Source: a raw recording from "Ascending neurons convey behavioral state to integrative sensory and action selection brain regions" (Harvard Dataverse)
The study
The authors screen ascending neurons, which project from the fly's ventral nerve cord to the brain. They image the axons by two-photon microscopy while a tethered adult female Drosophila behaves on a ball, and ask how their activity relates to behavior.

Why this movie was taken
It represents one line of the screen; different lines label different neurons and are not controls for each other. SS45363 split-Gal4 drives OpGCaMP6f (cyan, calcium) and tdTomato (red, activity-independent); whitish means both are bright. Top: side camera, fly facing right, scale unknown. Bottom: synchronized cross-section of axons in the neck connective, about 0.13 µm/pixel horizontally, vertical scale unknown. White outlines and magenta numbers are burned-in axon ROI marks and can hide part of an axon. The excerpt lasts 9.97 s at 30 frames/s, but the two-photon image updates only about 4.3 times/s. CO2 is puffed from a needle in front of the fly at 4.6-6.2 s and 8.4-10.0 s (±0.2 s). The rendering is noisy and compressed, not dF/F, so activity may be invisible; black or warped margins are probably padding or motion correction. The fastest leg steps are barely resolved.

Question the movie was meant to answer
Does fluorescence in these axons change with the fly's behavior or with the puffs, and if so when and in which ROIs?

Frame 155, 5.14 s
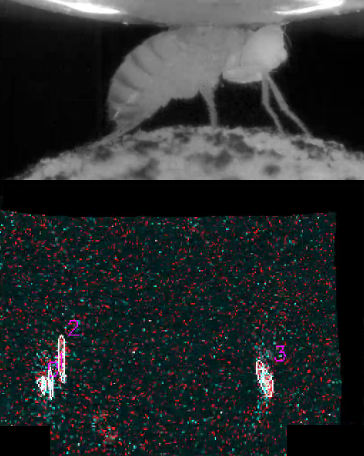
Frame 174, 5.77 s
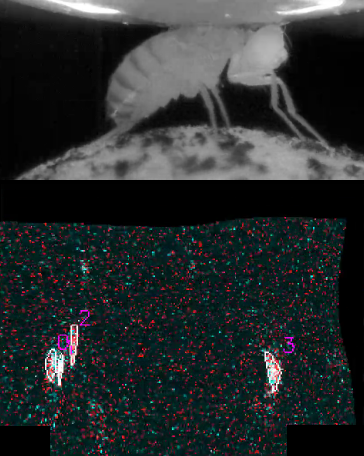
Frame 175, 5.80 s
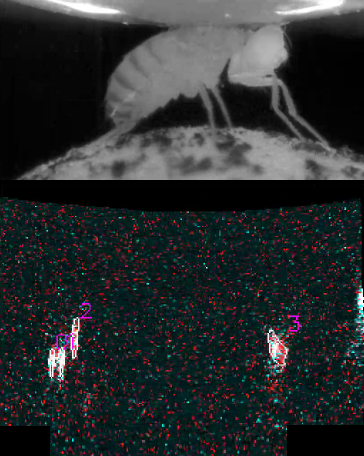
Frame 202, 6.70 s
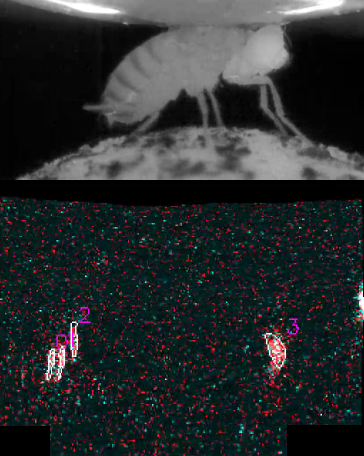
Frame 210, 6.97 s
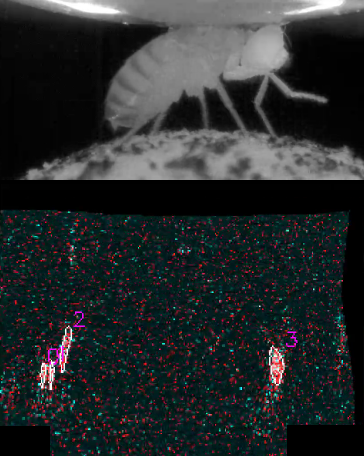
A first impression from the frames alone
The second retreat is about a tenth as long, but the axon response is not correspondingly smaller. Seen: the first puff accompanies backward walking for about 0.44 s followed by near-stillness. The second accompanies a push of less than 0.1 s, then forward walking and a return to rocking the ball. Yet at 8.84 s ROIs 0 and presumed 1 look at least as rich in OpGCaMP6f as at any earlier time. Larger backward pushes at 2.27-2.53 s gave no visible rise. Inference: the signal does not scale with backward travel, so the avoidance behavior may weaken or change while the ascending signal stays strong. With two trials and a different starting behavior (walking versus standing), habituation cannot be claimed.

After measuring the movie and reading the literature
Puff signal does not shrink with the retreat
When one fly got two puffs of gas about four seconds apart, it backed up only about a tenth as far the second time, yet nerve fibres running from its body to its brain still brightened to at least half of the first level, though more briefly.

The tests that would settle this, many puffs with varied retreats from the same starting behaviour, cannot be run here: the excerpt holds one fly and two puffs.

At the first puff the walking fly reversed and drove the ball back about 150-176 pixels; at the second, standing, it pushed about 20 pixels, walked forward and returned to rocking the ball. The ratio is 0.11-0.13, so the first reader's "a tenth" is right.

The axons did not follow that ratio. At 2 of 2 puffs calcium-indicator signal rose above +5 SD in ROIs 0/1 and above +6 SD in ROI 3, with no matching red rise. The second response was 0.75-0.86 of the first in the three brightest images, or 0.50-0.98 under other baselines and without the sheared image; its area was 0.51-0.77. It faded in about 0.7 s against 1.2-1.9 s. So "at least as rich" fails except for single-image peaks, which display clipping makes look alike.

By contrast, 0 of 9 pre-puff backward pushes, up to 99 pixels, were followed by a rise of 3 SD; the largest was +2.8 SD in ROI 3. Forward walking and standing gave no comparable rise. Both responses began around the puff marks, and extra cyan was on screen just before the second retreat, though slow imaging and uncertain puff times leave the order open.

What is seen is a lack of proportionality between retreat and signal in ROIs 0/1 and 3 of one fly. That the signal is sensory is inferred. Several results count against a simple puff signal: the second response ended well before the marked end of the puff, onset values were small, and cyan minus red stayed up to +2.5 SD around a spontaneous start-stop, so a startle or interruption signal remains possible. With two points, the larger retreat also had the larger area.

The other lines are weak checks, not replicates. SS36112 rose during its puff but had outliers outside it, R36G04 did not rise, and SS51046 drifted to +3.0 SD with no puff. The rises here exceed those.

The excerpt was chosen automatically from fluorescence traces, so large responses are favoured and later puffs are missing; compression and clipping could equalise peaks but not create two puff-timed, cyan-only rises.

The source paper, the nearest that I opened, already says that puff-responsive ascending neurons (SS36112) encode the puff rather than the backward walking it evokes. Earlier work found moonwalker ascending neurons active with pushing on the ball. What is left is one further example in another line. Habituation cannot be argued from it.

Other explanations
1. Startle or abrupt change of behaviour (about 20%). For: both puffs interrupt ongoing behaviour, and the shorter second response goes with a shorter interruption. Against: the spontaneous start-stop at 6.6-7.0 s gives 0/1 cyan mean -0.2 SD; but cyan minus red there is +1.9 mean, +2.5 max SD, possibly decay from puff 1.
2. Backward walking (about 8%). For: both rises accompany a retreat, and the larger retreat has the larger area (only two points). Against: 0 of 9 pre-puff pushes reach +3 SD. Rocking the ball may differ from true backward walking.
3. Motion, focus or display artefact as the main cause (about 4%). For: shear at 8.60-8.80 s and clipping. Against: red does not rise with it, the undistorted 8.87 s image still shows it, and comparable displacement at 0.27 and 2.59 s gives no rise.
4. Behaviour habituates while the axon signal persists: not testable. The fly walked before puff 1 and stood before puff 2, and the axon response also shortened.

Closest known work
Nearest, opened: PMC10076225 (source). Same: puff-responsive ANs in SS36112 do not encode the backward walking that puffs trigger. New here: only that one fly of another line, SS45363, shows the same dissociation across two puffs, with a shorter second response.
PMC6197219 (opened, passages): same preparation; MDN activity goes with backward-walking rotations, and dMAN activity with six-legged pushing on the ball. Differs: here 0 of 9 pre-puff pushes gave a clear rise.
PMC7710706 (not opened; abstract opening): backward-walking descending command circuit.
PMC3828193 and PMC4294572 (not opened; abstracts): cricket wind escape and wind-sensitive ascending interneurons.
PMC8568047 (not opened; abstract opening): habituating visual escape with brain imaging in zebrafish.

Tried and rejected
Ball tracker capped at 14 px/frame clipped fast steps; replaced by a 40 px search. ROI interiors from filled outlines were unstable because bright axons merge with the outline. A script splitting ROI 2 from 0/1 failed; a fixed window for ROI 2 was inconclusive. Display gain: background cyan changes by only 1-2 grey levels. Checked for excerpting and averaging: the excerpt was picked automatically from the authors' fluorescence traces, so the presence of large responses is selected for; later puffs are missing. Halved, compressed rendering and clipping can equalise peaks and blur areas but do not produce two puff-timed rises in cyan alone. Searches returned no paired-puff study of these neurons.

